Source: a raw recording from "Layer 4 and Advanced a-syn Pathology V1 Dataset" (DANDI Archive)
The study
The authors inject alpha-synuclein preformed fibrils, which seed Lewy-like aggregates, into mouse primary visual cortex (V1) and image neuronal calcium there in vivo months later, in layer 4 and, in another mouse line, at an advanced stage of pathology.

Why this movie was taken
It is one of many runs, collected to follow V1 activity with and without visual stimulation. This is a spontaneous run in live Scnn1a-Cre:GCaMP8s mouse 1303, 6 months after injection; the file does not say whether it received fibrils or was a control. GCaMP8s, mainly in layer 4 excitatory neurons, brightens when they fire; it does not label aggregates. Left: two-photon fluorescence, fixed contrast. Right: same field, rise above each pixel's 30th percentile in this clip (dF/F, black 0%, white +144%); fine speckle is noise and embossed edges are tissue motion. The clip is 59.6 s from a longer run: 150 frames, 0.4 s apart, each averaging four raw frames (10 Hz), so brief events are blurred. Frames were rigidly aligned (shifts up to 5 px), resized and smoothed. Depth and scale are not recorded; no stimulus times are given.

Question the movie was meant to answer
What spontaneous calcium activity do the labelled V1 neurons show in this field, and how is it distributed across cells and time?

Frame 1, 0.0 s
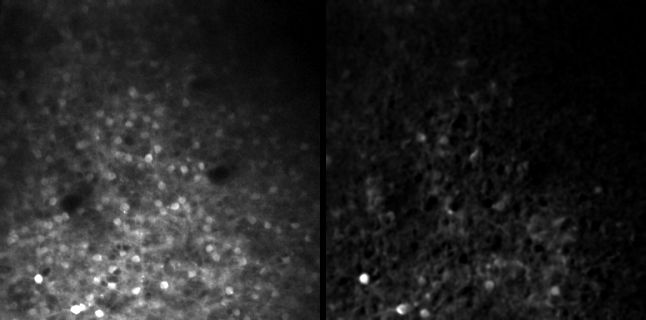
The labelled cells are mainly layer 4 excitatory neurons of mouse V1, which in healthy cortex receive visual drive from the thalamus, excite one another, and pass signals to the upper layers while local inhibitory cells restrain them. When such a neuron fires, calcium enters through voltage-gated channels and binds GCaMP8s, so the soma brightens and then dims as pumps and exchangers clear the calcium. With no stimulus times given, this run asks how firing is shared among the cells when the network drives itself. Fibril-seeded alpha-synuclein could alter that balance, but this mouse's treatment is unknown.

At the start the population is mostly quiet, with activity confined to a few cells. Dozens of somata sit in a glowing neuropil of dendrites and axons, yet only one neuron and a small nearby group at the same edge of the field stand far above their own baselines; a handful of others are weakly raised. Many resting somata look bright without a matching dF/F rise, so their brightness probably reflects indicator level or resting calcium. The two large dark gaps are probably blood vessels, which exclude the indicator. The dim far corner may have fewer labelled cells or poorer optical access, so its silence is not yet informative.

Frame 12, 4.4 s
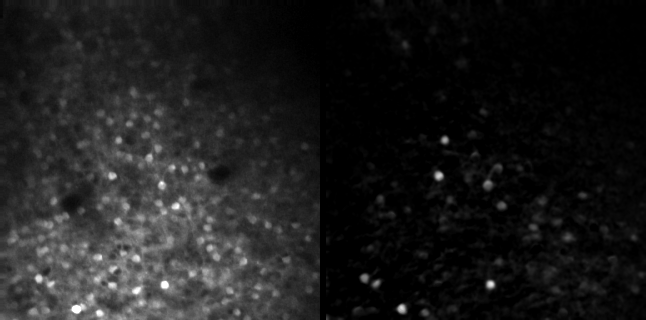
Firing passes among scattered neurons in a staggered sequence, within a loosely shared rise that recruits a minority. Between 1.2 and 2.8 s about ten separated cells climb and the neuropil reaches its peak near 2.0 s. One mid-field neuron lights up by 1.6 s and peaks at 2.0–2.4 s, as a small group to its right rises. A neuron just above it and another near the lower edge reach their peaks only around 3.6 s, and a further mid-field cell joins by 4.4 s. Meanwhile the strong early cell at lower left fades over several seconds while its immediate neighbour switches on at about 2.8 s, so adjacent cells are not simply locked together.

The lower-edge neuron stays high throughout. Several transients outlast what a single spike would probably produce, suggesting bursts or repeated firing plus slow calcium clearance. The neuropil is much lower by 4.4 s even as individual somata stay active, which probably means less shared input or summed activity in local axons and dendrites; tissue motion is clearest near 3.2 s, after the neuropil peak. Such activity is common in healthy cortex and does not reveal this mouse's treatment.

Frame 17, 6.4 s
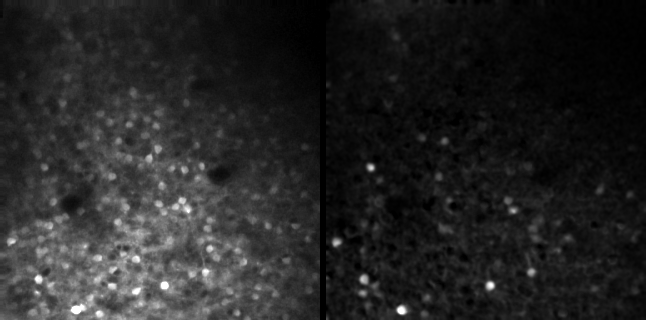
The active set turns over within two seconds: the mid-field neurons that fired earlier clear their calcium while others begin firing. The brightest of them has fallen to a weak residual by 6.4 s. A neuron at the left starts rising near 5.2 s and peaks around 5.6 s; two adjacent mid-field cells follow one after the other, at about 5.6 and 6.0 s, and a cell at the left margin climbs through 6.4 s. The lower neuron that peaked near 3.6 s dims until 5.6 s, then doubles its signal by 6.4 s, far more than the surrounding neuropil changes, so it has probably fired a second burst. The lower-edge neuron also recovers after a dip at 4.8 s.

Another neuron, at lower right, lights up abruptly at 6.0 s together with a thin process rising from it, and both are weaker by 6.4 s. The process is probably a dendrite lying in the imaging plane, with calcium entering as spikes spread back from the soma, though synaptic input could contribute. Several separated cells thus start within about a second as the neuropil climbs to 6.4 s. Their onsets are staggered and most neurons stay quiet, so this looks like loosely shared drive to a minority, not one population-wide event.

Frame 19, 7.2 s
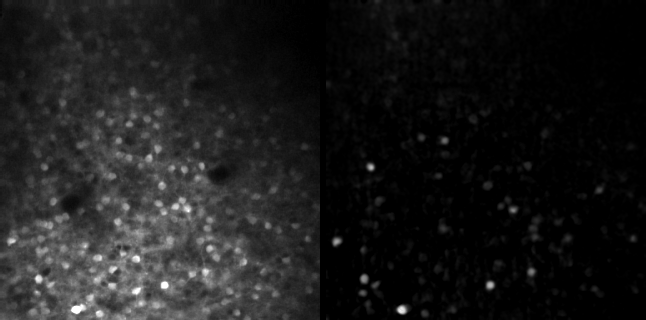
The network settles into a quieter moment: the cells that fired over the last two seconds are mostly clearing calcium, and no neuron starts a strong new transient. The lower neuron that rebounded dims steadily, and of the two adjacent mid-field cells, the upper one fades nearly to baseline while its neighbour stays clearly raised. Their different decays suggest that one fired more or for longer. The neuron at the lower edge remains high, so it is probably still firing or carries a large calcium load.

The lower-right neuron's thin process is still visible at 6.8 s but almost gone by 7.2 s, while its soma stays bright. A thin dendrite has more membrane per unit volume, so its pumps can clear calcium faster, although a small focus shift could also hide it.

The diffuse neuropil signal also drops across the field by 7.2 s, consistent with less summed activity in local axons and dendrites, though motion may add to the change.

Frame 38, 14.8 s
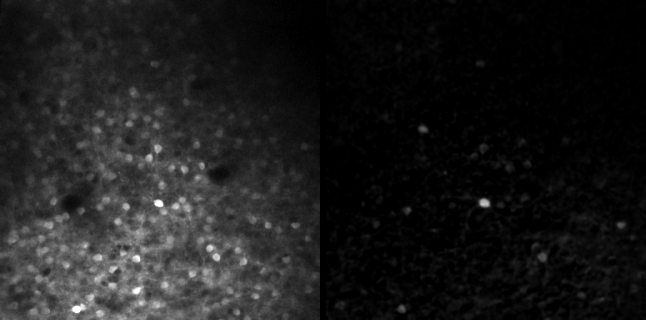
The network goes through a lull, a partly shared surge, then a return to sparse firing. The earlier active cells keep clearing calcium through 8.4 s. By 11.2 s a mid-field neuron that was weakly raised at 9.6 s is bright, several scattered cells are up, and the lower-edge and lower-right neurons brighten again, so they have probably fired new bursts. The neuropil rises with them as a fine mesh around silent somata, which fits summed activity in local axons and dendrites better than motion alone. A common input or a change in arousal could produce this, but neither was measured. Most cells still stay near baseline, so it is a modest coordinated rise within otherwise staggered firing.

The neuropil falls by 12.4 s, and the population is quiet by 13.6 s. One mid-field neuron, faint at 12.4 s, then climbs to dominate the field at 14.8 s without its close neighbours. The lower-edge neuron, active since the start of the clip, dipped near 9 s, peaked again at 11.2 s and has now dimmed, so its long signal came from repeated bursts rather than fixed brightness.

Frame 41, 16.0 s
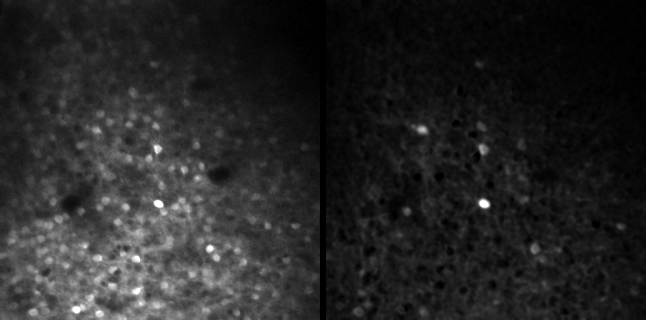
The mid-field neuron that began firing before 14.8 s climbs further by 15.2 s and stays near the top of the dF/F scale through 16.0 s, so it is probably still bursting and replacing calcium faster than it can clear it. Other cells join unevenly: a neuron above it rises steadily through 16.0 s, and the already raised upper-left cell strengthens at 16.0 s. At lower right, one of two adjacent neurons fades into the rising background while its neighbour brightens by 16.0 s, again suggesting separate firing in close neighbours.

The neuropil also rises broadly, by about 17% above its baseline at 16.0 s, while most somata stay quiet. The dark holes at resting somata do not show lost fluorescence: those cells brighten only slightly, so they look dark against axons and dendrites that brighten more. Shared synaptic input that leaves most cells below spike threshold, or summed activity in local axons and dendrites, would produce that pattern, and a uniform change in brightness would not. Tissue motion blurs the field at 15.6–16.0 s, so a small focus shift may still contribute.

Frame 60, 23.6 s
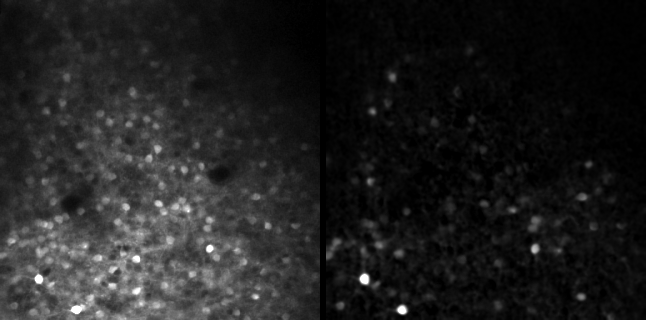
Activity spreads from the mid-field neuron to several other cells, with long firing episodes overlapping rather than replacing one another at once. The mid-field neuron remains strong through 20.0 s, halves by 21.2 s and is weak by 23.6 s, so its burst has probably ended and calcium clearance now dominates. A lower-left neuron begins by 17.2 s, reaches the top of the scale by 18.0 s and stays there. A lower-right neuron builds from 16.0 s to a peak near 19.6 s and rebounds at 23.6 s, while the lower-edge neuron joins by 21.2 s. Such plateaus probably need repeated spikes, although a saturated display hides their rhythm.

Other cells fire more briefly: as the raised upper-left cell fades, a close neighbour brightens around 20.0 s and is weak by 21.2 s. A loose cluster beside the mid-field neuron rises over 18.4–20.0 s, perhaps through shared input.

The neuropil dips after 16.0 s but stays raised throughout, returning to a similar peak near 22.0 s, strongest at lower left. Many more cells are active now than in the lull near 14 s, which favours a sustained, loosely shared rise in network activity over motion alone.

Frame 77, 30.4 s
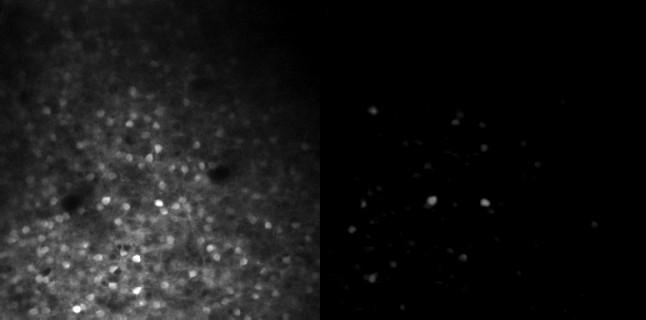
Firing shifts from lower neurons to mid-field cells as those long episodes end. The lower-left neuron stays at the top of the scale through 24.8 s, falls sharply by 26.0 s and is no brighter than the cell touching it by 27.2 s. The lower-edge neuron also declines to near baseline by 30.4 s. A neuron at far lower right, which began near 22.0 s, fires again to a peak at 24.4 s and then fades. All three have probably stopped bursting and are clearing calcium.

Meanwhile, the mid-field neuron that had fired until about 20 s builds unevenly from a weak residual to a strong signal by 28.8 s. A second, to its left, is faint at 27.2 s, peaks at 29.6 s and stays bright at 30.4 s. Their overlap could reflect shared input, but their different onsets do not require it.

The whole field rises and falls repeatedly, peaking near 26.8 and 29.2 s and dimming active and silent cells together. Resting somata swing less than the neuropil, which is not what a uniform brightness change would do, but focus could still contribute. Cells that stand out in the dim 30.4 s field are the firmest evidence of sparse firing.

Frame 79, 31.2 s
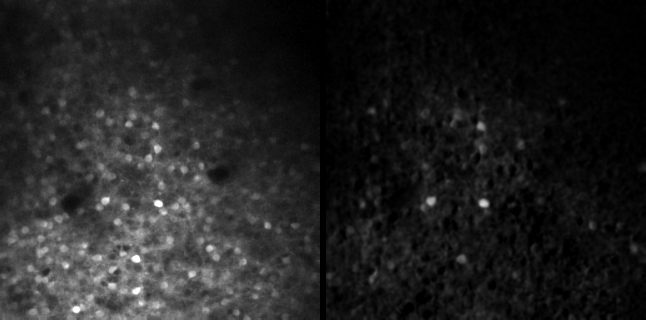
Two mid-field neurons keep firing or retain a high calcium load, while two other cells add brief or new transients beside them. The right-hand mid-field cell is strongest at 31.2 s and its partner stays high, so both episodes continue. A lower neuron, already weakly raised, jumps at 30.8 s and falls by 31.2 s, which probably reflects a short burst. A neuron in the upper mid-field is faint at 30.4 s and clearly bright by 31.2 s while similar resting cells nearby do not brighten, so firing is likelier than a focus change.

The neuropil rises as a fine mesh at 30.8 s, before the dark holes at resting somata and the obvious tissue shift at 31.2 s. Local axons and dendrites may have become active just before or as the animal moved, since arousal and movement can raise V1 activity in other mice. However, behaviour was not measured, and a small early focus change could also produce the mesh.

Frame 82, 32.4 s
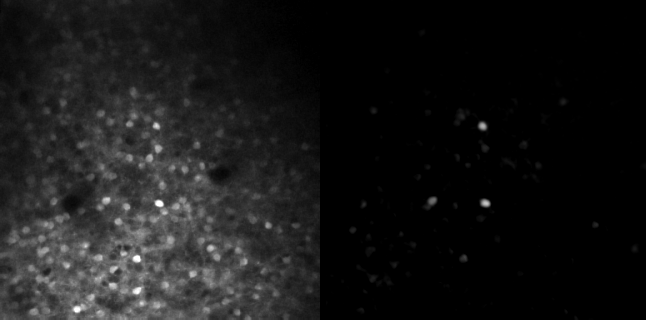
The upper mid-field neuron builds its new transient into one of the strongest signals in the field while the network activity around it subsides. Its soma brightens through 31.6 s to a peak at 32.0 s and loses about a third of that by 32.4 s, so it probably fired several spikes over about a second and is now clearing calcium. The two mid-field neurons below it diverge: the right one peaks at 31.6 s and stays strong, probably still bursting, whereas its left partner dims steadily, as expected if its firing has slowed and clearance is winning. The lower neuron that jumped at 30.8 s recovers at 31.6 s, perhaps with a second short burst, and keeps only a weak residual by 32.4 s.

The neuropil mesh fades in patches, lingering in the upper mid-field and lower left at 32.0 s and almost gone by 32.4 s. Axons and dendrites clearing calcium could produce this, and the tissue also settles, so returning focus may contribute. The upper neuron rises while this background falls, which supports its own firing rather than a field-wide brightness change.

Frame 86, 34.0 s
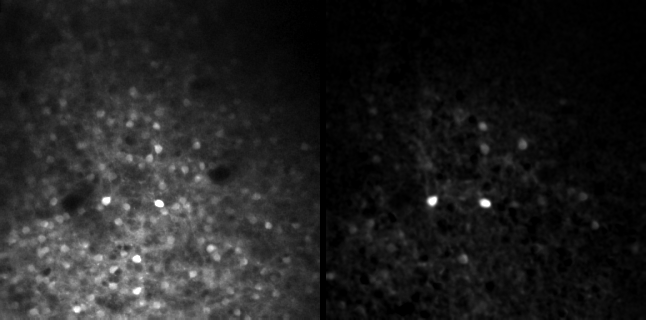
The left of the two mid-field neurons fires again before its calcium has fully cleared. Its soma is lowest at 32.4 s, is already rising at 32.8 s, and climbs through 33.2 and 33.6 s to the top of the dF/F scale at 34.0 s, a build-up that probably needs repeated spikes. Faint thin processes appear above it from 33.2 s; these may be its dendrites filling with calcium as spikes spread back from the soma, though they are hard to separate from the neuropil mesh. Its right partner stays strong throughout, so the pair now overlap at high calcium but reached it on different schedules.

The upper mid-field neuron keeps falling, to a little over half of its 32.0 s peak by 33.2 s and somewhat less by 34.0 s, so its burst has probably ended and clearance dominates. A neighbour to its right becomes moderately raised from 33.2 s and stays so.

The neuropil rises, dips at 33.6 s and rises again, with dark holes where resting somata brighten less than the mesh around them. The left neuron climbs even through the dip, which supports real firing.

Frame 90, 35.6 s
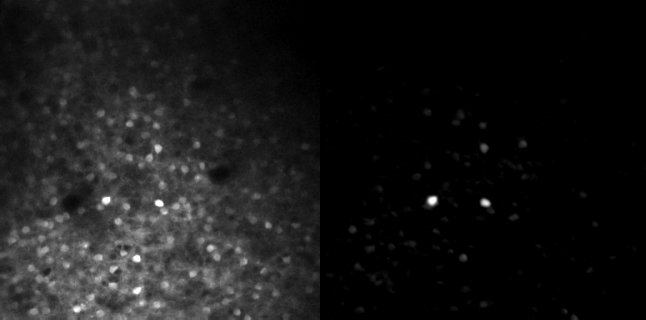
The two mid-field neurons keep their high calcium load but begin to part again, while the neuropil around them falls quiet. The left neuron stays near the top of the dF/F scale through 35.6 s, so it is probably still spiking, whereas its right partner loses about a quarter of its signal by 35.6 s, which may mark slower firing. The faint processes above the left neuron persist to about 35.2 s and are lost by 35.6 s. A small cell to the lower right of the pair appears at 35.2 s and is weaker by 35.6 s, a possible brief transient, though motion could contribute.

The neuropil mesh drops first on the right side and is almost gone everywhere by 35.6 s, probably because summed activity in axons and dendrites falls. Many resting somata, dark holes at 34.4 s, become faint raised spots by 35.6 s. They have not started firing: their own fluorescence falls too, but by less than the neuropil's, so they stand out as the background drops. A focus change need not be involved, although the tissue does move near 34.4 and 35.2 s.

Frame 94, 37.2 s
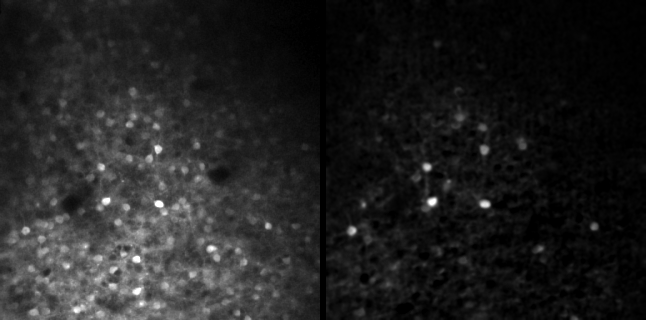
Several scattered neurons start firing at nearly the same time, while the two mid-field cells keep their high calcium load. The neuron just above the left of the pair is faint until 36.4 s, then brightens through 36.8 s to a strong signal at 37.2 s, and a cell near the left margin follows almost the same course. A neuron far to the right rises slightly earlier, from about 36.4 s. The right mid-field cell dims until 36.8 s and then recovers, which may be renewed spiking.

At 37.2 s a thin process runs between the left neuron and the newly active cell above it, and another rises from the left-margin cell. Like the lower-right neuron's process seen earlier, they point the same way, so they are probably apical dendrites in a plane tilted relative to the cortical surface, not connections between cells.

The neuropil also rises from 36.4 s, but tissue motion accompanies it. Shared input or arousal could link these onsets; focus change alone would not explain such selective brightening.

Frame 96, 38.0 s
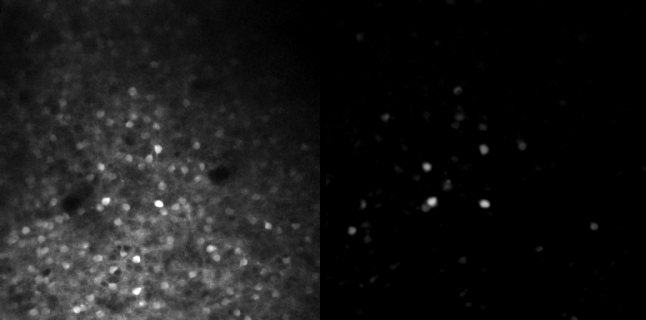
The neurons that began firing together are now past their peaks and clearing calcium, so their shared onset was probably a short burst rather than the start of a longer network event. The left-margin cell falls fastest, to a moderate signal by 38.0 s, while the neuron above the left of the mid-field pair dims more gently and keeps about two thirds of its peak. The far-right neuron also weakens. The left member of the pair, which has been slipping from the top of the scale since about 36.0 s, falls further, and its right partner dims only at 38.0 s, so spiking has probably slowed in both, although their calcium load remains high.

The thin process between the left neuron and the cell above it is faint at 37.6 s and gone by 38.0 s, before either soma clears. Fast dendritic clearance could explain this, but the neuropil mesh vanishes and the whole field dims too, so a field-wide change, including focus, may contribute both to this loss and to part of the shared dimming. Two upper-field cells stand out weakly by 38.0 s, too faint to establish new firing.

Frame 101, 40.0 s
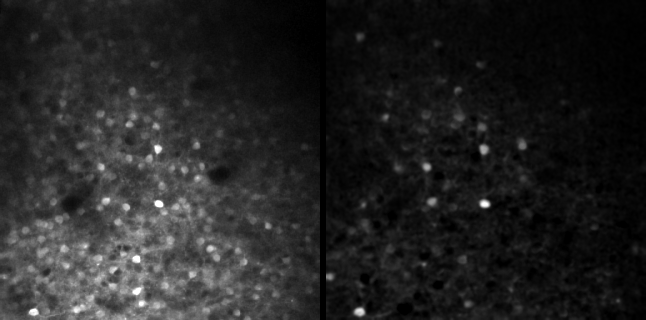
The two mid-field neurons now separate clearly: the right one fires again while the left one stops and clears its calcium. The right soma recovers to near the top of the dF/F scale by 38.8 s and holds there, whereas the left pauses until 38.8 s and then dims to a moderate signal by 40.0 s. Opposite courses in such close cells cannot come from a shared brightness change. The left-margin and far-right neurons keep fading, which supports their earlier joint onset being a short burst. The cell above the left neuron behaves differently: it stops fading near 38.4 s and brightens again by 40.0 s, so it is probably still spiking.

A neuron at the lower-left edge is inconspicuous at 39.6 s and among the brightest cells at 40.0 s, probably a new burst.

The neuropil rises from 39.2 s, with dark holes at some resting somata by 40.0 s. Those somata hold their own brightness while the mesh around them brightens, as expected from active axons and dendrites, though focus could contribute. The thin process above the left neuron faintly reappears while that soma is dimming but the cell above is brightening, so it could belong to either.

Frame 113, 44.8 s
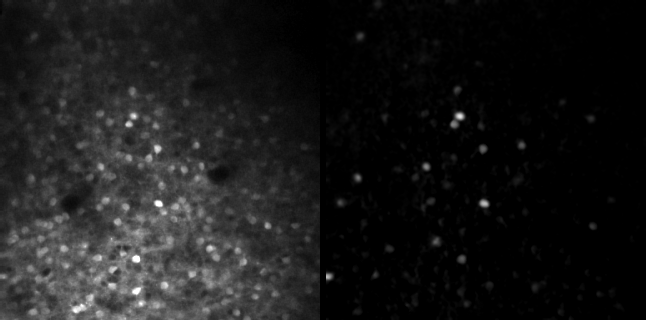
Network activity rises to a shared peak near 43 s, in which several separated neurons begin firing at nearly the same time as older episodes wind down. Two touching somata in the upper mid-field go from faint at 42.4 s to bright by 43.2 s, one at the top of the dF/F scale, and two cells near the left margin appear over the same step. The neuropil peaks with them, at 42.8–43.2 s, and more cells are active from 40 s on than during the preceding several seconds. Shared excitatory input or a brief arousal change probably recruited them. The touching pair rises and then dims together, although fluorescence spilling between them may exaggerate the match.

The lower-left-edge neuron's burst ends after 40.8 s and its calcium clears by about 43.2 s, while another cell at the left margin, active since 39.2 s, stays high to 44.4 s. The right mid-field neuron holds its plateau to 43.2 s, then dims as its firing probably slows, while its left partner fades towards baseline and the cell above the latter stays strong to 44.4 s. A small cell between the pair brightens around 42.0 s and decays.

By 44.8 s the neuropil signal collapses everywhere and the whole field dims. The newly active somata still stand out, which supports real firing.

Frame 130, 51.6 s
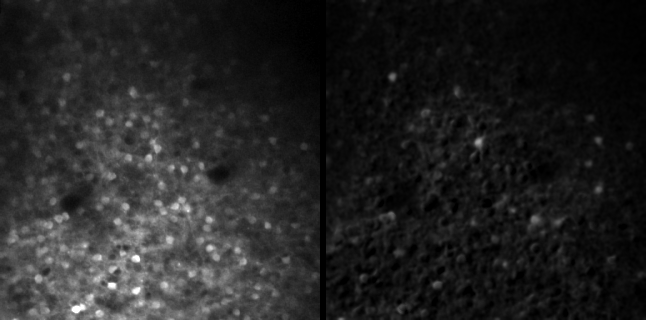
The population shifts to a weaker, sparser pattern as most cells that fired together at 43 s clear their calcium. The touching upper pair and the two mid-field neurons fade to near baseline by 48.0 s, so that shared recruitment did not start a lasting network event.

New firing remains local. At the lower edge, the neuron touching the early lower-edge cell brightens from 45.2 s and peaks near 46.8 s. An upper-left neuron, inconspicuous at 46.0 s, is bright by 47.2 s and remains raised to 51.6 s. It is the strongest signal in the nearly silent 49.2 s field, which argues for real, probably repeated spiking. Just below the fading right mid-field neuron, one cell peaks near 46.8 s and its neighbour near 48.0 s, again suggesting separate bursts in close neighbours. A cell farther right joins by 50.4 s.

The neuropil rises briefly at 47.2, 49.6 and 51.6 s, with evident tissue motion. An upper mid-field soma brightens around 47.2 and 51.6 s, so its apparent repeated firing is uncertain; movement-linked activity is possible, but focus change probably contributes.

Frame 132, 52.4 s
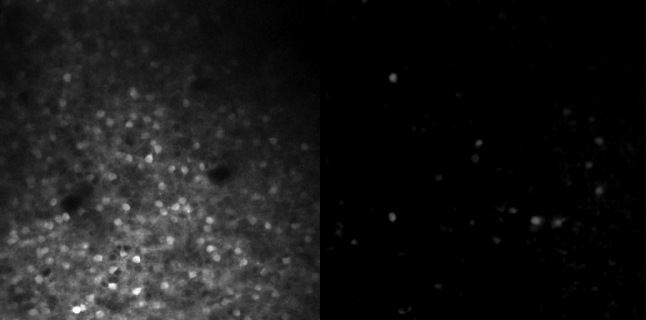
The network falls back to sparse firing, with a few cells keeping their calcium while the shared background disappears. The neuron just below the left vessel is the clearest new recruit: it is a blurred rise at 51.6 s, stands out by 52.0 s and still shows clearly at 52.4 s as the field dims around it. It has probably fired several spikes, without strongly recruiting the cell touching it.

The upper-left neuron remains raised, and the lower-right pair and several far-right cells keep weaker signals, consistent with continued spiking or slow clearance.

The neuropil mesh fades by 52.0 s and is gone by 52.4 s. The soma-edge relief vanishes with it as the tissue settles, so motion is part of the change, and axonal and dendritic clearance may be another. A dark hole at one mid-field soma becomes a faint raised spot, as happens when the background falls further than a resting soma does. The bright neuron directly above that soma dims but outlasts the mesh, which suggests that some of its signal was real firing.

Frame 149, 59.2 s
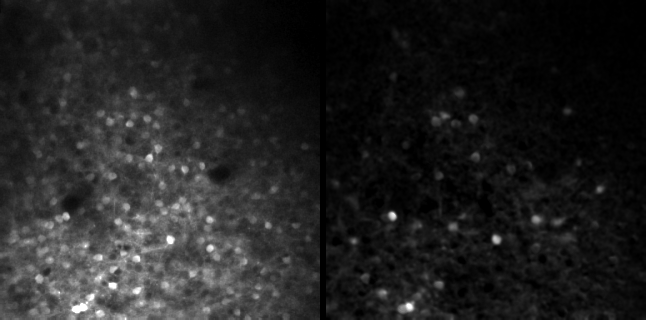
The network moves from a few long firing episodes to a late recruitment of scattered cells. The neuron just below the left vessel builds unevenly to near the top of the dF/F scale at 56.8 s and is still strong at 59.2 s, which probably needs repeated spiking. The upper-left neuron fades close to baseline by 56.0 s, so its episode has ended. Two cells near the lower-left edge, only weakly raised earlier, are clearly bright by 56.8 s; one stays bright while the other weakens by 59.2 s.

A lower mid-field neuron, silent at 58.0 s, is among the strongest at 59.2 s, as several clustered upper mid-field somata rise modestly. Shared input or arousal could link these onsets. The neuropil also rises at 54.8, 56.8 and 59.2 s. Tissue displacement accompanies the first two, so focus changes probably contribute there. From 58.4 s the tissue is comparatively steady while the neuropil and the number of active cells rise together, which makes a small shared recruitment more likely, though the upper cluster remains weak. The lower mid-field burst, nearly complete within a single 0.4 s step, is not easily explained by focus.

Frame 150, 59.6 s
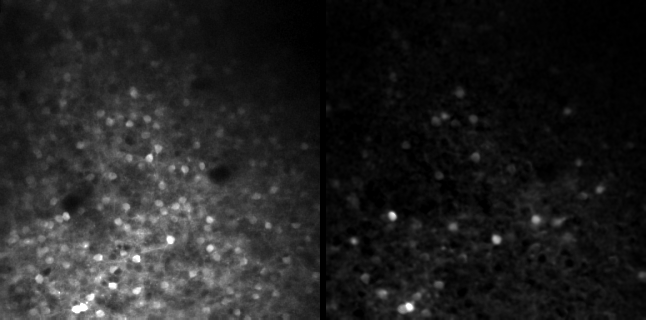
The population barely changes in this last step: the neurons already firing hold their calcium while the weaker late recruits start to dim. The lower mid-field neuron stays nearly as bright as at 59.2 s, as do the cell below the left vessel and the brighter lower-left-edge cell, so each is either still spiking or has only begun clearing calcium. The upper mid-field cluster weakens unevenly, consistent with the end of a small shared burst, but a focus change remains possible because the fine neuropil texture also shifts. A cell at the far-right margin appears only now, and motion could have carried it into view.

Across the clip, spontaneous firing is sparse and staggered, with episodes from about a second to over ten seconds. It also waxes and wanes: more cells are active, over a brighter neuropil, during about 0–7, 16–25 and 39–45 s than in between. Close neighbours often fire separately within these epochs. Individual brief neuropil surges remain uncertain where tissue moved, but the slow swings do not track motion. Nothing here identifies the mouse's treatment, which would require comparison with known fibril-injected and control animals.

